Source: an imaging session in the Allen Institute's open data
# Volleys, twin synapses and scattered visual signals: an hour of input to one cortical neuron

While a mouse sat still in front of a natural film, one neuron in its visual cortex was struck about every four seconds by a volley of glutamate. Each volley lasted some 40 milliseconds and arrived across the sampled dendrites together. The film made volleys several times more common than a noise pattern did, yet it did not set their timing: they fell at different moments on every showing. Volleys often drew a modest response from the cell, but most of its largest outputs came without one.

The recording held a second surprise. Two synapses 64 micrometres apart released glutamate together throughout the hour, as though one axon had contacted the cell twice. All of this comes from one neuron in one mouse.

## The cell and the experiment

A pyramidal neuron in layer 2/3 of primary visual cortex collects thousands of excitatory synapses. They come from neighbouring cells, from layer 4, from the thalamus and from other cortical areas. Each releases glutamate when its own axon fires, so watching glutamate on one cell's dendrites samples the circuit from that cell's point of view.

This neuron had spiny dendrites and a cell body 124 µm below the surface, and was presumably a pyramidal cell near the top of layer 2/3. It carried a fast green glutamate sensor, iGluSnFR4f, and a red calcium sensor, RCaMP3. Calcium in the cell body served as an indirect measure of firing. A two-photon microscope followed eleven stretches of dendrite at two depths, about 100 and 150 times a second. Calcium rose in all eleven during the cell body's largest events, as expected if they belonged to this cell. They held 129 release sites, counting signals within about a micrometre as one. A site is roughly a synapse, though faint ones may mix several.

The mouse, a 16-week-old male, had no task and was free to run on a disc, which it did for a tenth of the 65 minutes. About three minutes of imaging were lost to movement. The mouse saw three clips from the film *Touch of Evil*, shuffled versions of those clips, and five minutes of "zebra noise", a pattern of shifting black and white stripes. Each was shown five times, interleaved with gratings drifting in eight directions.

The cell body's signal faded early. Calcium transients above 30% fell from 13 per minute in the first five minutes to fewer than one per minute after the tenth, and resting red fluorescence eventually dropped by 69%. Bleaching is the likely cause, but a real fall in firing cannot be excluded. The glutamate signals stayed usable to the end.

## Input arrives in volleys that ride a slow rhythm

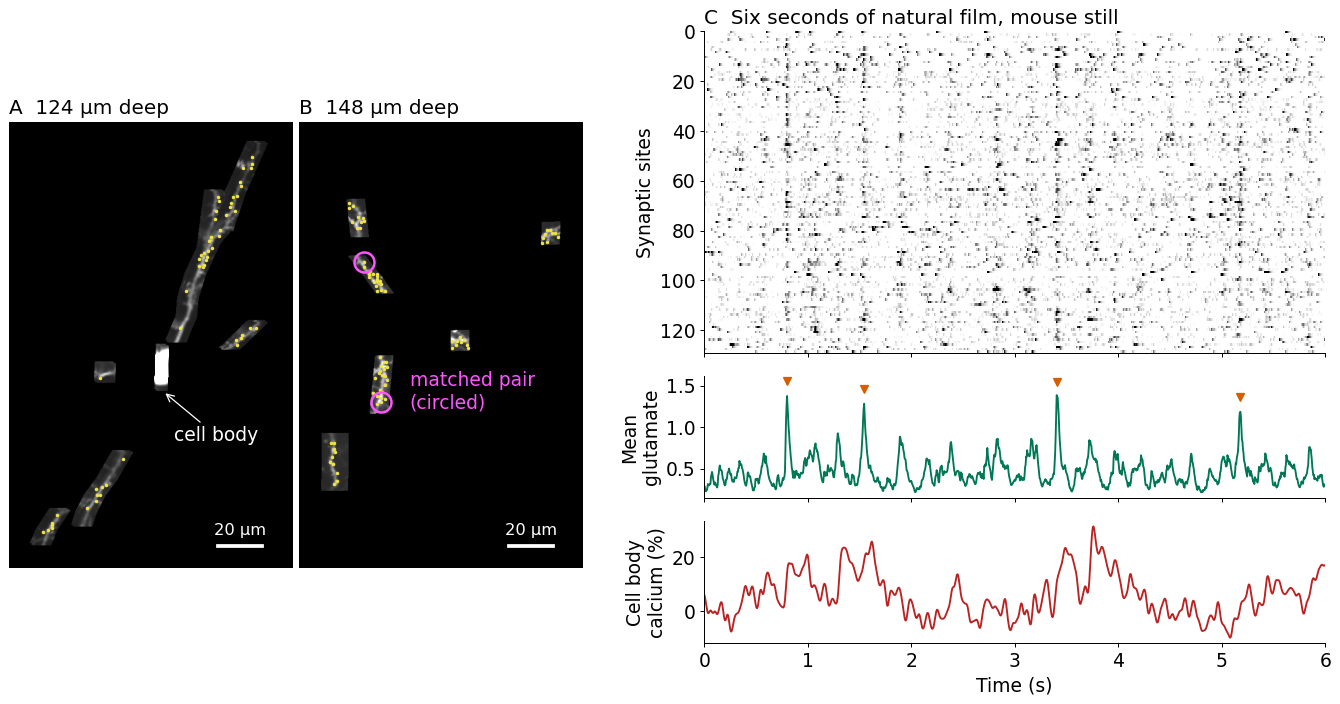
*A, B: The imaged dendrites, with release sites in yellow. C: Glutamate at every site (darker means more), its average, and calcium in the cell body. Triangles mark volleys. This stretch was chosen for being rich in them.*

Most of the time the synapses acted almost independently. The fast signals of a typical pair correlated at only 0.03. But 335 times in the hour, their average shot up by more than four times its usual fluctuation. These volleys peaked at 2.4 times the mean glutamate signal and were 38 ms wide at half height. When each site's record was shifted in time against the others, no peak that high remained.

In a typical volley, 22% of sites reached a level that they otherwise reached 5% of the time. Membership changed from one volley to the next, and 126 of the 129 sites joined more often than chance. A volley detected at one depth had a counterpart at the other in 71 to 82% of cases, against 7 to 8% at random moments. Green fluorescence also rose by 2% at the cell body, which has few excitatory synapses, so some of the glutamate may have spilled over from synapses on other cells.

Volleys were the tallest crests of an ongoing rhythm of four to five cycles a second. On average, smaller crests came about 240 ms before and 250 ms after, with troughs between. Movement of the brain is a poor explanation. Volleys were just as large and as frequent when the disc moved less than a tenth of a millimetre in two seconds, and both rhythm and volleys weakened when the mouse ran.

Other work has found a 3 to 5 Hz rhythm in the visual cortex of awake mice. It reduces the responsiveness of cortical neurons (Einstein and colleagues, 2017) and has been tied to the loop between cortex and thalamus (Nestvogel and McCormick, 2022). The volleys are probably that rhythm seen from the receiving end, with many upstream cells firing together after a shared pause. The thalamus was not recorded here, so this identification rests on frequency and behaviour.

## Natural film invites volleys but does not time them

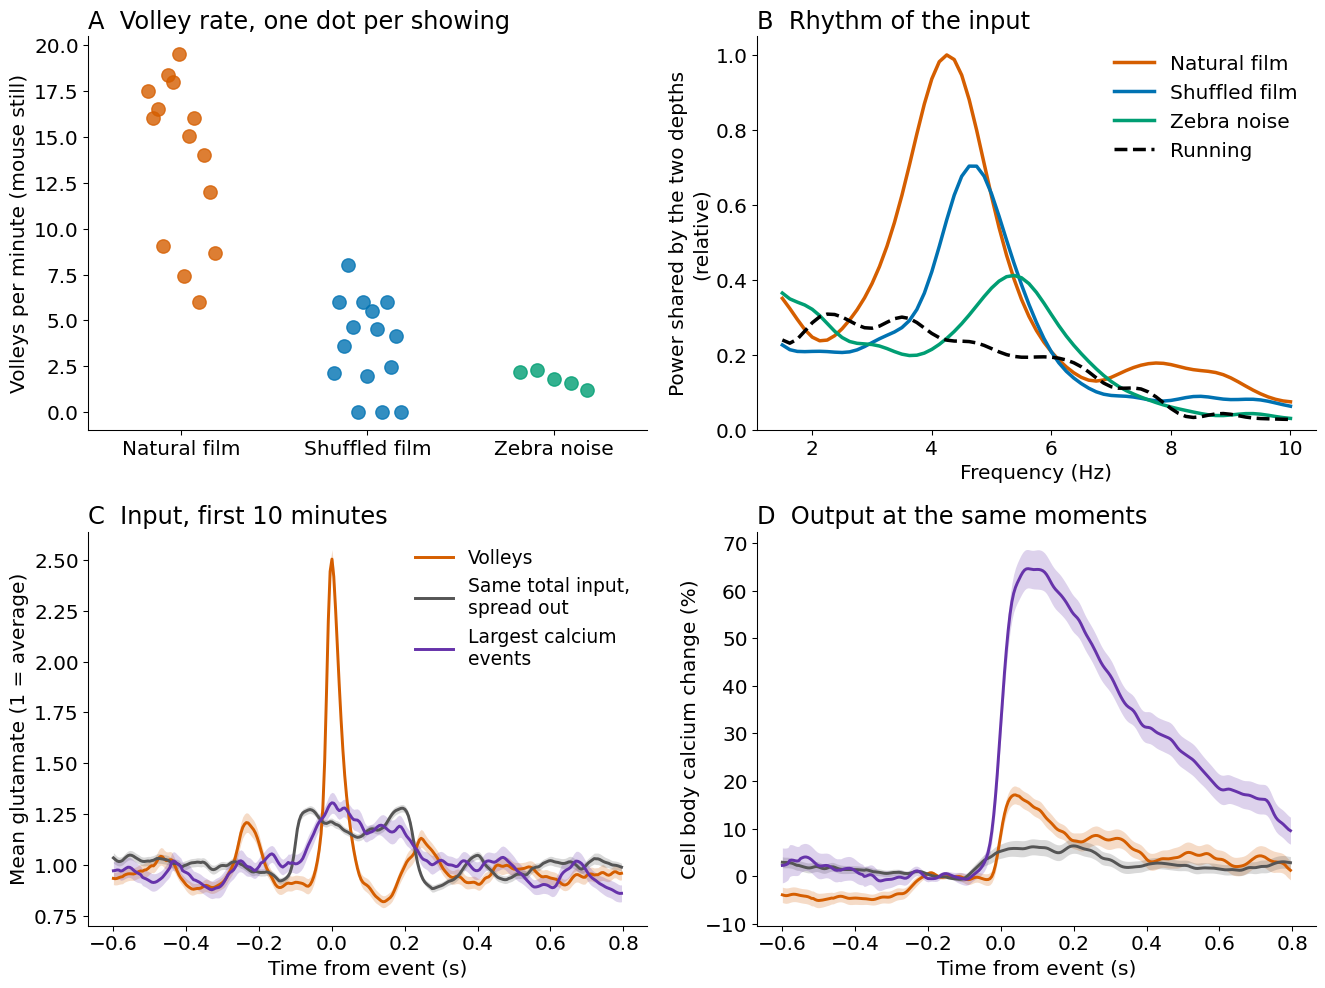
*A: Volley rate in each showing. B: The rhythm under each stimulus in the still mouse, and during running. C, D: Input and output around volleys (orange), around longer rises in glutamate of about the same total size (grey), and around the cell's largest calcium events (purple). Shading is the standard error.*

In the still mouse, the dendrites received 15.8 volleys per minute during natural film, 4.0 during shuffled film and 1.8 during zebra noise. The contrast was sharpest for the tallest crests, and film exceeded noise only about threefold when somewhat smaller ones were counted. Twelve of the 14 film showings with enough stillness had a higher rate than every one of the 15 shuffled showings. The difference held early and late in the session, and at each depth separately. Yet the mean glutamate signal, which includes a floor of noise and so understates changes, differed by less than 3% between the three stimuli. The stimulus seemed to change how input was packed in time far more than its amount.

The rhythm's pace changed too. It peaked near 4.3 Hz during natural film, 4.8 Hz during shuffled film and 5.4 Hz during zebra noise. The slowest rhythm was also the strongest.

One might expect particular moments in the film to trigger volleys, but they did not. Of 186 film volleys, only 8 fell within 50 ms of a volley in another showing of the same clip, where chance predicted 14. This also argues against stray light from the screen. The rate seemed to build over the first 20 seconds of film and to linger for about five seconds afterwards, although few transitions were available. Both observations suggest that the film put the circuit into a state in which it generated volleys by itself.

Nothing here shows that the circuit recognises natural scenes. The brief grey intervals between gratings also had a fairly high rate, 8.7 per minute, and gratings had 6.2. The zebra noise was also nominally smaller on the screen than the films. A plainer guess is that a slowly changing film drives this patch of cortex weakly and leaves it free to synchronise, while rapid change keeps breaking up the synchrony. The mouse may also have grown drowsier, or moved its eyes differently, during the film. No measurement of the eye was available to tell these apart.

## Volleys drive the cell, but most of its largest outputs come without one

In the first ten minutes, while the cell's calcium signal was strong, 70 volleys raised calcium by 17% on average. The taller a crest of input, the more likely a response: a distinct transient followed 3% of the smallest crests, 14% of middling ones and about four in ten volleys. Calcium was still raised 100 to 200 ms later, when green fluorescence at the cell body had returned to baseline, so the response was not simply one colour leaking into the other. During natural film, volleys accompanied 21 of the cell's 76 transients.

The cell's 43 largest events in those minutes, each a rise of more than 50% and probably a burst of spikes, mostly looked different. Only four coincided with a volley, where chance predicted one. Around these events, glutamate rose on average to just 1.3 times its mean, against 2.5 times for the volleys of the same period, and stayed raised for about 300 ms. Averaged over a third of a second, the two kinds of input were similar, at 15 to 20% above the mean.

Longer input was not in itself more effective, however. On 167 occasions glutamate rose by about the same total amount without a volley, and calcium then rose by only 6% on average. Allowing for their looser timing, these episodes drew about half the response that volleys did. Either kind of input was accompanied by one of the largest events only 6 to 7% of the time.

Volleys probably work because inputs that arrive together add up before their effects decay. They may also recruit inhibitory neurons that cut the response short after a spike or two. What tipped the cell into its largest events was not evident in the summed input. Particular synapses, dendrites outside the view and a lapse in inhibition are all candidates, and all are guesses.

## Two distant synapses appear to share one axon

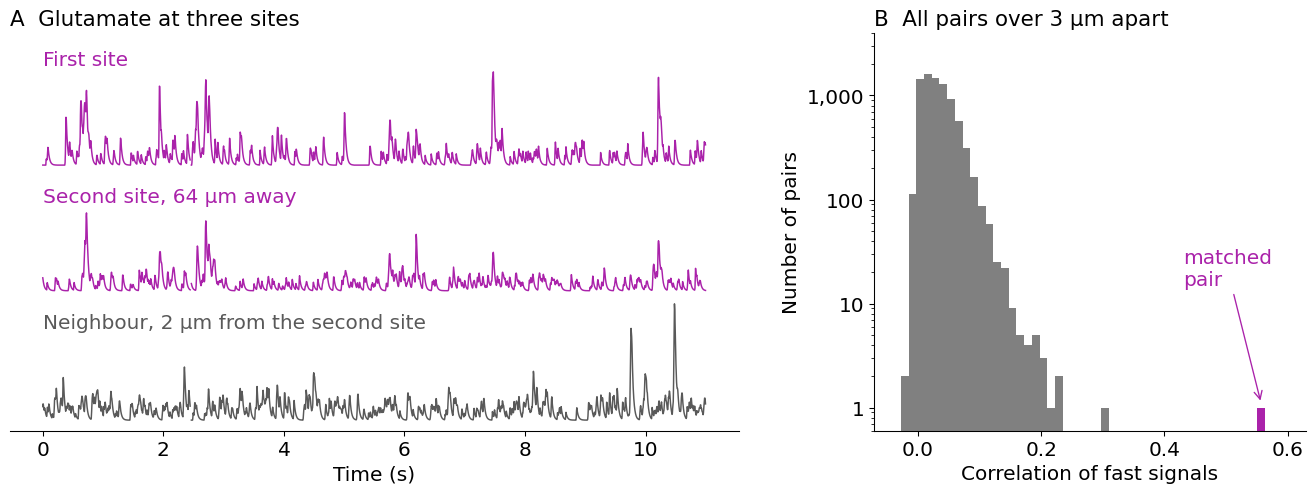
*A: The two matched sites release together, while a close neighbour goes its own way. B: Their correlation stands apart from all other pairs. The vertical scale is logarithmic.*

Among 8,114 pairs of sites more than 3 µm apart, one stood alone. Its members lay 64 µm apart on separate stretches of dendrite and correlated at 0.56. The next best pair reached 0.30. When either member had one of its largest events, the other responded strongly within about 15 ms on 73 to 80% of occasions. A typical site did so on 6%. Neither led the other by as much as 5 ms.

The coupling was indifferent to circumstance. It stayed between 0.51 and 0.59 in every quarter of the session, under every stimulus, on the grey screen, during running, and with volleys left out. Both sites followed the visual stimuli only weakly, so a shared view of the screen cannot account for it. Movement or scattered light should also have affected nearby sites, but neighbours as close as 2 µm to one member correlated with the other at no more than 0.07.

The simplest explanation is one presynaptic neuron with two terminals. Its spikes would reach both nearly at once, and each would release a variable amount of glutamate. Consistent with this, the sizes of simultaneous events matched only moderately, correlating at about 0.4. Electron microscopy of mouse visual cortex shows that about 11% of connections between layer 2/3 pyramidal cells involve more than one synapse, and that the two contacts of a double connection lie a median of 46.5 µm apart (Dorkenwald and colleagues, 2022). The pair seen here fits that anatomy, although its axon was not traced. Other shared axons with less dependable release could have gone unnoticed.

## A scattered minority of inputs resembles the cell's visual response

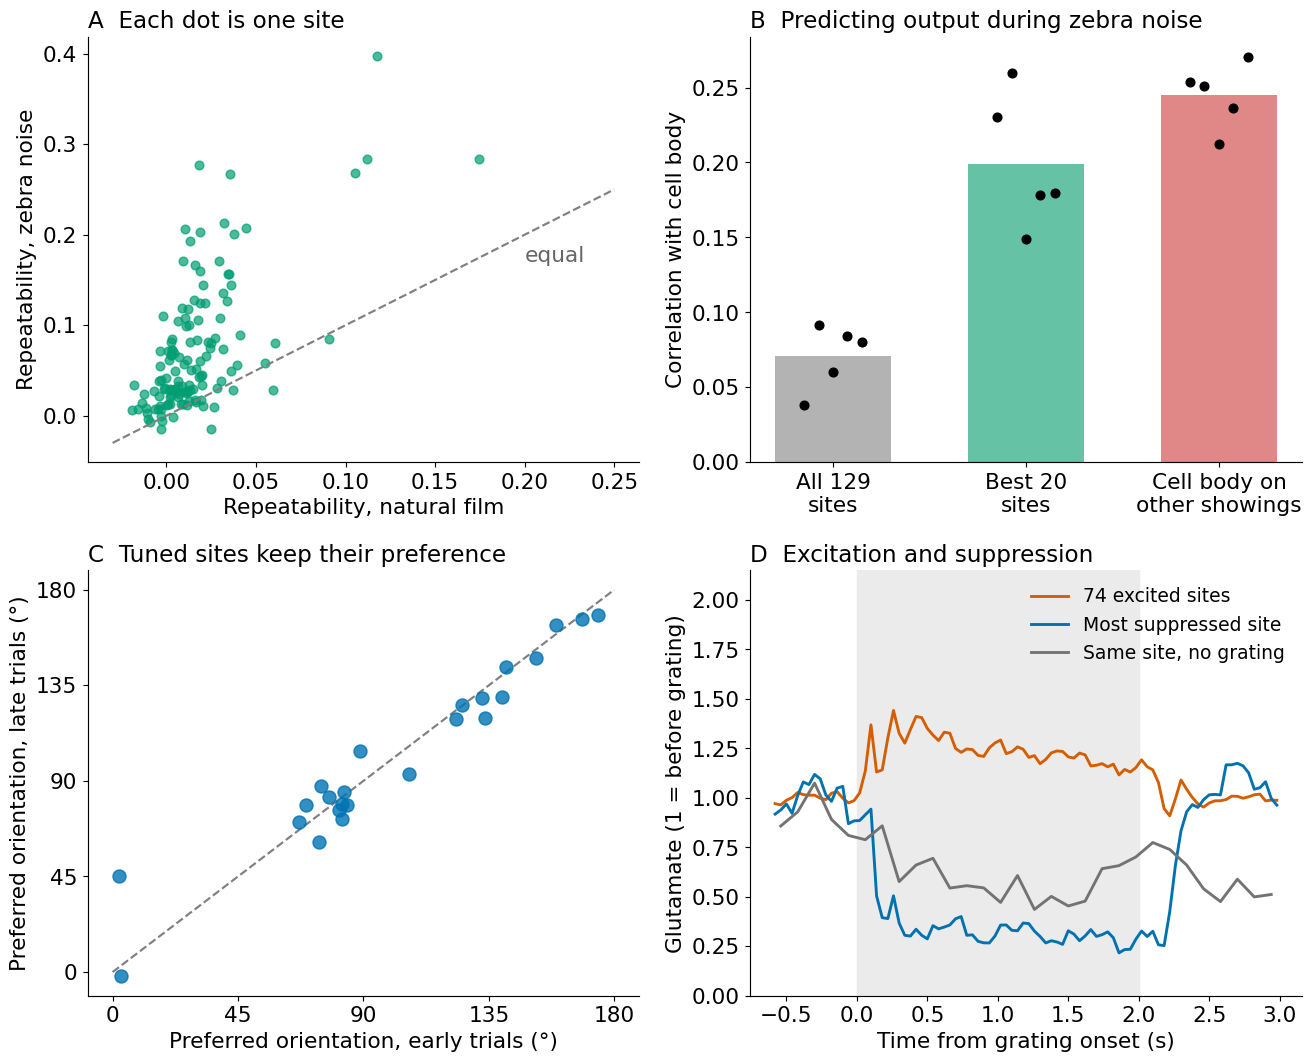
*A: Repeatability is the correlation between two showings of one stimulus. B: How well inputs predict the cell body, with one dot per showing. C: Orientation preference in the two halves of the grating trials. D: Responses to gratings, which were on during the shaded period.*

The stimulus that produced the fewest volleys produced the most faithful responses. Zebra noise drove a repeatable pattern at 114 of the 129 sites, against 46 for natural film and 39 for shuffled film. Cutting the noise to the films' length still left 107. Single showings were noisy even so. The median site's repeatability was 0.05 for zebra noise and 0.012 for film, and the best site reached 0.40. Leaving out the volleys hardly helped the film, so they were not merely hiding a strong response. The cell body shared this bias, with a repeatability of 0.15 for zebra noise and none detectable for the films.

Only some inputs clearly favoured the same moments of zebra noise as the cell did. Thirty-three sites rose and fell with the cell body, six did the opposite, and 90 showed no clear relation. Noise probably hid some matches, since nearly half of the most repeatable third of sites matched the cell. These comparisons used different showings for input and output, so they reflect shared visual preference and cannot come from shared noise.

All sites added together predicted the cell's response poorly, with a correlation of 0.07. The 20 best-matched sites, chosen on other parts of the stimulus, reached 0.20. That approaches the 0.24 obtained by predicting the cell from its own, largely faded, responses on other showings. Some of the advantage came from cleaner signals, since the 20 most repeatable sites reached 0.15 without being chosen for their match.

The best-matched sites were spread over eight of the eleven stretches of dendrite. More generally, neighbours were barely more alike than strangers. After allowing for noise, the responses of sites 2 to 10 µm apart correlated at 0.12, against 0.08 for sites on different stretches. This small excess was no greater than for any two sites on one stretch, and it was not significant among the clearest sites. The cell's preference may therefore arise from a dispersed set of like-minded inputs, perhaps with stronger synapses. Glutamate reports release and not its electrical effect, so their strength remains unknown.

## Synapses hold different, stable preferences, and a few are suppressed

Gratings raised glutamate at 74 sites, by a median of 20% over the preceding grey screen. Against the few blank trials the rise was nearer 15%, and was clear at no more than about 20 sites. Summed input peaked 85 ms after onset, dipped, and peaked again at 250 ms, a ringing at about 6 Hz that was somewhat faster than the ongoing rhythm.

Twenty-eight sites were tuned to the grating's angle, and about half of them also told opposite directions of motion apart. Of the 25 tuned mainly by excitation, 11 preferred orientations near 90°, nine near 135°, five near 0° and none near 45°. The cell thus received a mixed but lopsided sample. Its summed input rose for all eight directions, by 9 to 16%. The cell body showed no significant tuning, but gratings began only after its signal had faded.

Preferences mostly held steady. Among 24 sites that were tuned in the first half of the trials, the preferred orientation had moved by a median of 5° in the second half, roughly half an hour later. Most stayed within about 15°. This is expected if each site inherits its tuning from one presynaptic cell.

Eight sites released less during gratings than just before. Only three also fell clearly below their level on blank trials, so the others may simply have been recovering from the previous grating. The strongest case was suppressed by all eight directions. Its signal dropped by 66% from the preceding level, ending 41% below its level on blank trials, and rebounded about 0.3 seconds after the grating vanished. Its axon behaves like the suppressed-by-contrast cells known from the mouse retina, thalamus and cortex, though its origin is unknown. At least one of this neuron's inputs therefore signals that a pattern has gone away.

## Running adds input and weakens the rhythm

During running, at a median of about 5 cm per second, the mean glutamate signal was 8% higher after allowing for stimulus and slow drift. Seventy-three sites increased significantly, by a median of 13% and at most 36%, and none decreased. Movement can inflate such signals. A second measure, which includes each site's resting brightness, gave about 40 increases and five decreases. The 30 or so sites that rose by both measures are the safer count. Sites tended to keep their sensitivity to running between the earlier and later parts of the session, with a correlation of 0.55.

Meanwhile the rhythm's peak disappeared. Only 19 volleys occurred during running, where the rates at rest predicted 42. The fall was clearest during natural film, from 15.8 to 4.4 per minute.

Running is known to amplify the visual responses of cortical neurons (Niell and Stryker, 2010), but these inputs showed no such gain. At the excited sites, the extra glutamate evoked by a grating was not detectably different in 40 running trials and 92 still trials, and if anything 10 to 20% smaller during running. A site's sensitivity to running was also unrelated to its grating response. Running seemed to add a steady background, probably through the arousal that accompanies it. Such a background could bring the cell nearer to threshold and so amplify its output, but the mouse began running too late for the faded calcium signal to test this.

## What this neuron suggests

Across stimuli and behaviour, the average glutamate signal on these dendrites changed only modestly. Its timing changed much more. Stillness and natural film gathered input into brief volleys, apparently timed from within the brain, which drove the cell at least as well as the same input spread out. Zebra noise produced few volleys and engaged particular synapses at repeatable moments, and the cell's visual response resembled a scattered minority of them. The summed input thus helped to predict when this neuron would respond, but explained little of its largest outputs or of its visual preference.

